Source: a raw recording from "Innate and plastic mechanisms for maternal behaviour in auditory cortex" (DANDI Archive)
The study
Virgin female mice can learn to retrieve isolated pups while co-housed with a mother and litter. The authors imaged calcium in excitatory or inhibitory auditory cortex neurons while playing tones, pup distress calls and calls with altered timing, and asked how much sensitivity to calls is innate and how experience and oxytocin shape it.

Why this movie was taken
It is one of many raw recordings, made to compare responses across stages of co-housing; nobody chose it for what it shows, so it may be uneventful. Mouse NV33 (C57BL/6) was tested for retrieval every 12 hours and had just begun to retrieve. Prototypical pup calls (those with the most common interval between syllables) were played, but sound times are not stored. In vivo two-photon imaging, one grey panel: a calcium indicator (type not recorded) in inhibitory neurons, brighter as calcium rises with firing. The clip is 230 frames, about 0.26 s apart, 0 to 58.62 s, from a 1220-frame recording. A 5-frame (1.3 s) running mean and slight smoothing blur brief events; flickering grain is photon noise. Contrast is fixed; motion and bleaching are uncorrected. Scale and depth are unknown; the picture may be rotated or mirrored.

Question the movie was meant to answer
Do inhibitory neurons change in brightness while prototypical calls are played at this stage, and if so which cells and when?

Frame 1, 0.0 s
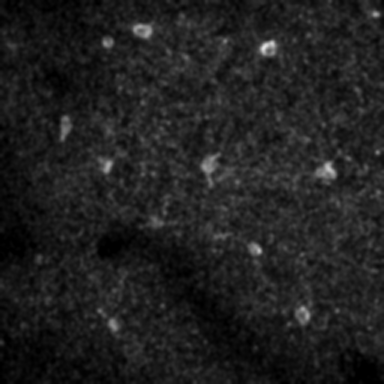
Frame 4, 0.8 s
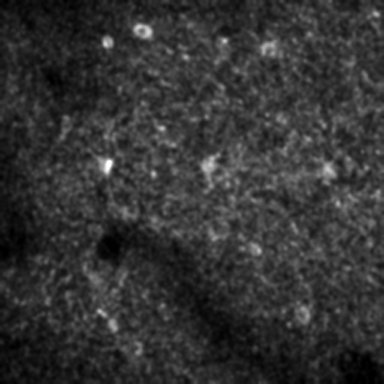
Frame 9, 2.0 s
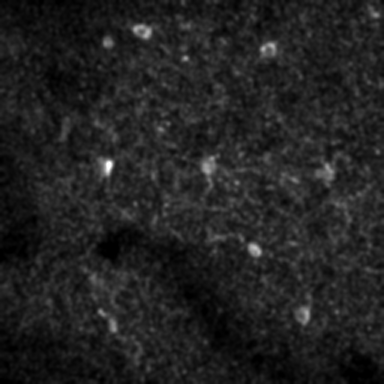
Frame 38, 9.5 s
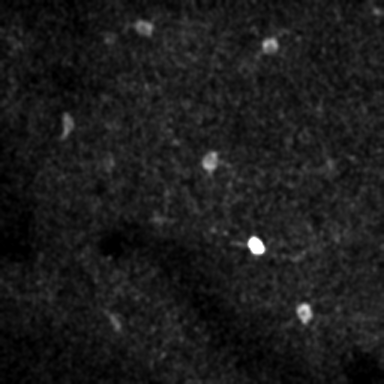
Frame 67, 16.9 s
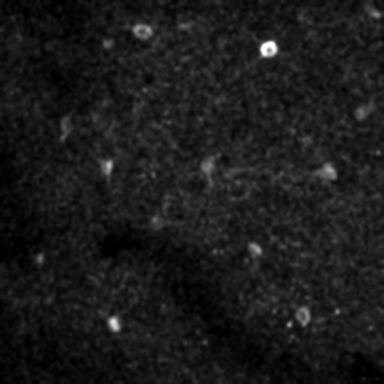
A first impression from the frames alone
Neuropil flares begin at the start of 40-frame blocks counted from the first frame of the recording. Seen: the four strong flares peak near frames 5, 85, 125 and 205. They begin near frames 1, 79-81, 120 and 201, so onset as well as spacing falls on a 40-frame grid whose zero is the start of the file. The notes report the fixed spacing; the alignment with frame 1 narrows the cause. A free-running cortical rhythm would have no reason to start with the recording. Inference: either a call comes at the start of each block, or block starts carry their own event, such as scanner or shutter noise, a restart after a gap between joined trials, or a startle to that noise. The retained fine pattern favours calcium in dendrites and axons, but the depth shift at each flare fits a brief body movement as well. This ambiguity must be resolved before any frame-locked signal in this recording is read as a call response.

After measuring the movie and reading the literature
Brain glow follows a fixed 10-second playback schedule
In three of six recordings, whole-field flashes of inhibitory fibres in the mouse's sound-processing cortex fall on the same 10.24-second schedule, as expected of responses to scheduled sounds, and hints of a three-sound rotation remain unproven.

Inhibitory neurites across this field of auditory cortex brighten together for about 1.3 s and then return to baseline. What is missing comes first: no sound log, timestamps or unsmoothed full recording could be examined, so a sound as the cause is inferred.

The timing is real. All 4 flares in the clip peak at phase 5 of a 40-frame, 10.24 s grid. The reader mistook clip frame 1 for the start of the recording; it is raw 161, four blocks in. Flares at the same phase, within one or two frames, appear in 3 of 6 recordings, from clips starting at unrelated raw frames. Two of 6 show no clear locking, including one from the same mouse at the same stage. The 5-frame mean widens each flare and moves its apparent onset about two frames early, but neither averaging nor the choice of excerpt can create a common phase across files. The fixed contrast and 8-bit clipping can distort amplitudes.

Scheduled sound is the best explanation (about 80%). The flare scales with tissue brightness rather than adding equally everywhere, which argues against stray light, and in 2 of the 3 movies with flares the same fine pattern returns each time. Lateral movement is small at flares. Depth was not measured; one soma dims in three of four flares and several look broader, so a small shift remains possible.

The reader also missed that 2 of 6 slots are nearly empty. Strengths run 0.93, 0.10, 0.74, then 1.19, 0.09, 0.64, as if three sounds took turns and one were weak; the session name lists three calls. In 3 of 3 movies with flares the trace matches itself better at three slots than at two, though narrowly in one. Chance alone gives that one time in eight. Permutation gives p = 0.067, 0.067 and 0.20 singly, 0.0017 together after selection, and 0.012 over all six movies. I put the rotation at about 60%.

Movement is the main rival. In this clip both empty slots hold the only large bouts, during which a few somata brighten, and running is known to reduce evoked responses in auditory cortex. Elsewhere the relation is inconsistent: one weak slot in 0912 is still, and a strong one in 1013 has the largest bout. Still slots are too few to decide, and spatial maps do not separate the supposed sounds.

A noise at each block start would have to fail twice in six, so it is less likely but not excluded. The source paper could not be opened; evoked inhibitory activity is its subject. Among papers opened, the nearest subtracts neuropil. What remains new is modest: a trial clock for files stored without sound times. Folding all 1220 frames at 120, using still trials only, would test the rotation.

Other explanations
1. Identical non-sound event at every block start (scanner or shutter noise, restart). Predicts a flare in every block: 2 of 6 are empty here, though movement coincides with both. Movement runs smoothly across the edge at raw 200. Median frame-to-frame displacement is 0.10 px at edges and elsewhere, but the largest step is at an edge in main (1.02 vs 0.73) and 0912 (0.70 vs 0.50) and not in the other four. Frame timestamps are not available. About 10% as main cause.
2. Movement suppressing the response in the empty slots. In main 2 of 2 empty slots hold the only large bouts (amplitude-motion r = -0.86) and no still weak slot exists. Also r = -0.80 in 0902. Against: -0.16 in 0912 and +0.40 in 1013; 0912 slot 20 is weak (0.196) at 0.5 px; 1013 slot 6 is strong (0.131) at 2.4 px. 1013 slot 8 is weak at 1.9 px and does not speak against it. Sole cause of the empty slots about 30%.
3. Movement or depth shift causing the flare. Lateral movement is small at flares; depth untested. The four- to fivefold smaller tissue change during 3-4 px bouts argues against. About 4%.
4. Light leak. Predicts an equal addition to all pixels; instead 71 in the darkest and 363 in the brightest band in main, 0.3 and 19 in 1013. About 2%.
5. Startle or arousal to the sound. The second bout begins at raw 321, right at a grid line, so a sound-triggered movement there is possible; the first begins 9 frames before its line. No flare is accompanied by a large bout.
6. Free-running rhythm. Unlikely given one phase in three recordings; about 1%.

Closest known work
Nearest opened: PMC11538960 (passages on 'neuropil'): two-photon auditory cortex responses to mouse vocalizations; subtracts 70% of the neuropil signal. Same kind of experiment; differs in age and in treating neuropil as contamination.
PMC7677212 (source): tried, could not be opened; may already state the schedule.
PMC10499203 (opened): locomotion gives net suppression of sound-evoked responses in excitatory auditory cortex cells; bears on rival 2.
PMC8058405 (opened): running lowers evoked firing and sound encoding in narrow- and regular-spiking cells; bears on rival 2.
PMC6751373 (abstract only): movement and VIP cells in auditory cortex.
PMC8387235 (opened, no match for two-photon or neuropil).
Left as new: only the trial clock recovered from files stored without sound times, and the possible three-item rotation.

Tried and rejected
Still-slot test: keeping slots with peak displacement below 1 px leaves none of the weak class in main, one in 0912 (slot 20, 0.196 against 0.851 and 0.734) and one in 1013 (slot 11, 0.047, against only slot 10 at 0.074). Too few to separate rotation from movement.
Token-specific spatial maps: not more alike within than between slot classes (main 0.45 and 0.41 within, 0.38-0.48 between; 0912 among slots 18, 19, 21, 22: 0.58 and 0.36 within, 0.36-0.53 between). This gives no support to different sounds.
Fine-structure repeat in 1013: none measurable.
Splices at block edges: edge-straddling correlations 0.716, 0.692, 0.522, 0.545, 0.621 against a 5-95% range of 0.505-0.740; no splice detected, but flares and a bout lie beside the edges, so sensitivity is poor. No identical consecutive frames.
Slot class 2 weakest: true of the means in all six movies, but three lack clear flares and a peak before slot 8 lowers 0819's value, so not counted.
Not possible: folding all 1220 raw frames, timestamps, sound logs.

